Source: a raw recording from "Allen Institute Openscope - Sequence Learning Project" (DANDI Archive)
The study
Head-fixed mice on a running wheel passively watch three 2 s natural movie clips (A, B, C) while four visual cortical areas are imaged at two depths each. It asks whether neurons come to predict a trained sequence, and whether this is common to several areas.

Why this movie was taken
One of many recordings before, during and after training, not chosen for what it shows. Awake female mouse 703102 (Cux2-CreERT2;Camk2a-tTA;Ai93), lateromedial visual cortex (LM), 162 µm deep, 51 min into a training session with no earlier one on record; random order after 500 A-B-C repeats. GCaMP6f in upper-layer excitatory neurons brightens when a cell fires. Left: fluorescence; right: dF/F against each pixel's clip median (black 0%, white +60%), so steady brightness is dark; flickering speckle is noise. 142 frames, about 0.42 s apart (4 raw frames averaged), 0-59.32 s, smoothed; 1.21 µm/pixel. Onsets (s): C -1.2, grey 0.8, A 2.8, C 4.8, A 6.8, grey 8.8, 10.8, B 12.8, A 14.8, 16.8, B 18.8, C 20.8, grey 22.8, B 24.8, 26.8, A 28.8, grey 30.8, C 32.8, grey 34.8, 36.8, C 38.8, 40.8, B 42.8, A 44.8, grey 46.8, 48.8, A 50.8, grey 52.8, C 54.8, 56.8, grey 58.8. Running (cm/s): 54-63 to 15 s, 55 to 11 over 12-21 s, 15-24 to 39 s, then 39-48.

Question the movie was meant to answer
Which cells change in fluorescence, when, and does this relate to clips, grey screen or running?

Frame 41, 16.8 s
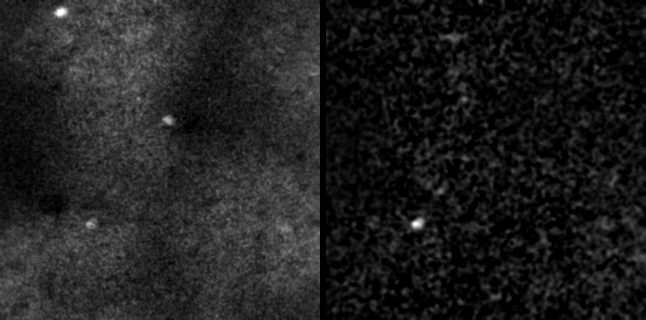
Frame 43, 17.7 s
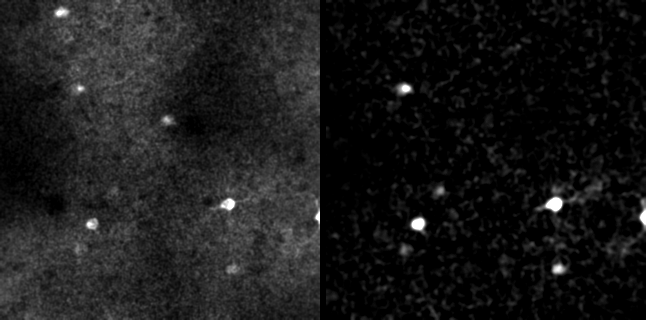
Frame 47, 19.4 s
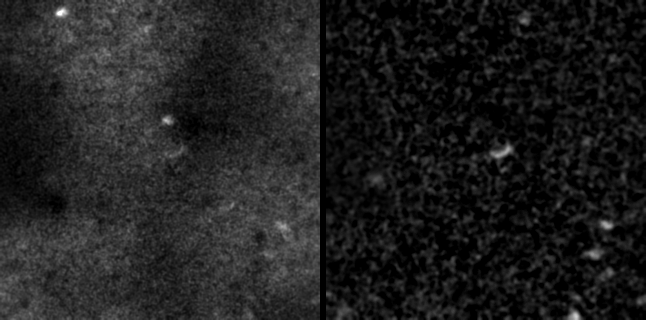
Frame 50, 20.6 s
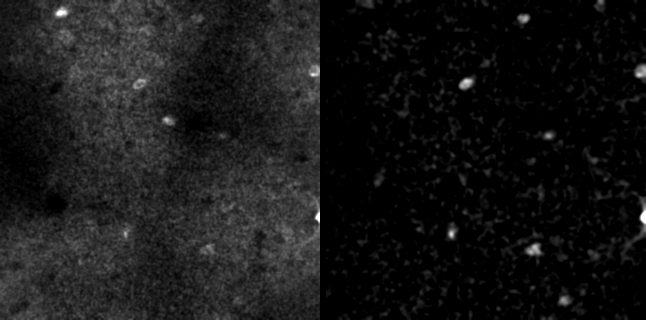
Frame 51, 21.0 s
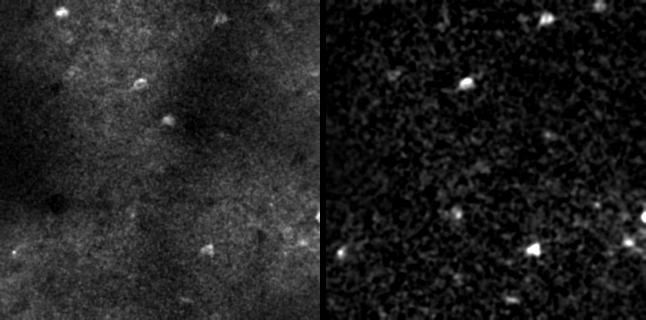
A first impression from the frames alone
B's leading cell is weak only when B follows A, its trained predecessor. Seen: this soma fires very strongly within about 0.5 s of B when B follows grey (13.0 and 25.2 s), B (26.9 s) or C (43.3 s). In the only A-to-B transition (18.9-19.4 s) it reaches about a quarter of its first strength. The notes offered slow running, but the strong responses at 25.2 and 26.9 s came at slow running too. B's upper-edge cell 1.4 s in kept its usual strength, so B as a whole was not weakened. Inference: after 500 A-B-C repeats, a weaker reply to an expected B onset fits expectation suppression. Adaptation from two preceding As, deceleration or chance fit as well. Against a general rule, C's onset cells were as weak after grey as after B at slow running, and A's onset pair was weak after B as well as after C. One A-to-B case only.

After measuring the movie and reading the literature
B cell is erratic, not weak only after A
A mouse visual-cortex cell that fires at the start of movie clip B was weak the one time B followed clip A, but over three recordings it was weak equally often after A (4 of 6 times) and after B or C (4 of 6), and once fired fully after A, so the weak reply was not specific to the trained order.

The decisive training test cannot be run: no pre-training movie or eye data are offered, and each movie is one minute. What can be tested is whether the weakness belongs to A.

The event is real. In LM, one lower-right soma fires at clip B and nothing else in the main movie. Its five B peaks are 103, 20, 95, 63 and 75% dF/F; the 20% is the only A-to-B transition. It is well above noise (SD 2.6%), in the same soma, with no shift or local focus loss; saturation makes the strong replies underestimates. The upper-edge B cell was normal then, though halved at C-to-B.

Two later movies of the same mouse show the same cell. A patch around it matches at r = 0.88 and 0.83, next-best below 0.3, within 1 px of the predicted place. It still prefers B after 7 and 15 days. More A-B-C training should leave expectation suppression at least as strong. Instead, B after A gave 1 and 112% on day 141, and 33, 0 and 78% on day 149. Over 19 B onsets, replies under a quarter of the session maximum came in 4 of 6 A-B cases, 4 of 6 after B or C and 1 of 7 after grey. A minus B/C averaged 0.00, with a wide interval of -0.33 to +0.34. So weakness is not confined to A; a modest effect is not excluded.

Running is not required: it was zero all through day 141, while replies spanned 1 to 131%. The A, A, B case on day 149 gave 78%, against double-A adaptation.

The cell does reply more after grey than after clips (strong in 6 of 7 against 3 of 12; p = 0.002, robust to leaving out any session, but post hoc and not exceptionless). Six movies lean likewise (54 cell-clip pairs, p = 0.007, not independent), while LM alone does not reach significance (p = 0.11). Adaptation or contrast onset is the ordinary reading, and is inference; brain state and gaze are untested.

Measurements against my reading: A-onset cells in LM were weaker after C (uncorrected p = 0.027), and all movies lean towards weaker replies after trained predecessors (p = 0.10), while LM B-onset cells lean the other way.

The nearest paper opened, PMC8397750, reports stable timing with variable gain for V1 movie responses. PMC10849505 found little order-error signal in V1 after sequence training; PMC9981605 did find gain for unexpected gratings. No paper of this project was found. What is left is one LM cell: a single A-to-B case in a one-minute excerpt made a variable cell look like a rule.

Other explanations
1. A-specific expectation suppression, about 0.05. For: the main-movie trial; only 1 of 6 A-B replies was strong; A-onset cells in the three LM movies were weaker after C, the cyclic predecessor (median -0.23, 18 cell-sessions, uncorrected p = 0.027, one of many tests, shared trials); 53 cell-clip pairs in all movies lean the same way (median -0.12, p = 0.10). Against: 112% after A on day 141; equally weak after B or C; B-onset cells in LM lean the other way (+0.19, n = 8, p = 0.20).

2. Any preceding clip weakens the reply relative to grey (adaptation or contrast onset), about 0.5 as a contributor. For: 6 of 7 strong after grey against 3 of 12 after clips; 54 cell-clip pairs in six movies, median +0.15, p = 0.007, not independent and including this cell. Against: LM alone p = 0.11; 15% after grey at 8.8 s on day 141; 112% after A.

3. Adaptation by two As. Against: A, A, B on day 149 gave 78%, the largest of that day's 3 A-B replies; one case.

4. Slow running or deceleration. Running is not required (strong replies at slow running and at zero). Deceleration on that one trial is not excluded, about 0.1.

5. Motion, focus or saturation: no sign of them as the cause.

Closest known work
Nearest: PMC8397750 (opened, passages), mouse V1 natural movies. Same: movie-locked episodes of single neurons keep their timing across weeks while gain varies, on top of high within-session trial variability. Differs: V1, no manipulated predecessor. Left as new: one LM cell, 19 trials over 15 days, with a grey-versus-clip difference.

PMC10849505 (opened, passages): L2/3 V1 trained on grating sequences; little evidence of order prediction errors, raised activity at omissions. Differs: V1, gratings, baseline day available.

PMC9981605 (opened, passages): higher gain to unexpected gratings in V1, with adaptation modelled too. Points towards expectation effects; differs in area, stimulus and within-session regularity.

PMC12803279 (opened, first part): V1 oddball study separating stimulus-specific adaptation from global expectation. Differs: gratings, V1.

PMC8967903 (abstract only): running affects higher visual areas with differing sign.

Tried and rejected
- A against all other predecessors: Mann-Whitney p = 0.20, permutation p = 0.12; the lean towards weaker after A comes from the grey trials. A against B/C: p = 1.0 / 0.60.
- Interval since last B: no correlation.
- Reference correlation seemed lower in strong trials; with active pixels removed the difference vanished.
- Trained versus other clips in six movies: p = 0.10.
- Grey effect within one session: p = 0.10, 0.15, 0.049; significant only pooled.
- Shared activity elsewhere as a state measure: pooled rho 0.41, p = 0.08.
- Not runnable: pre-training blocks, rest of the 20 min block, pupil or gaze.

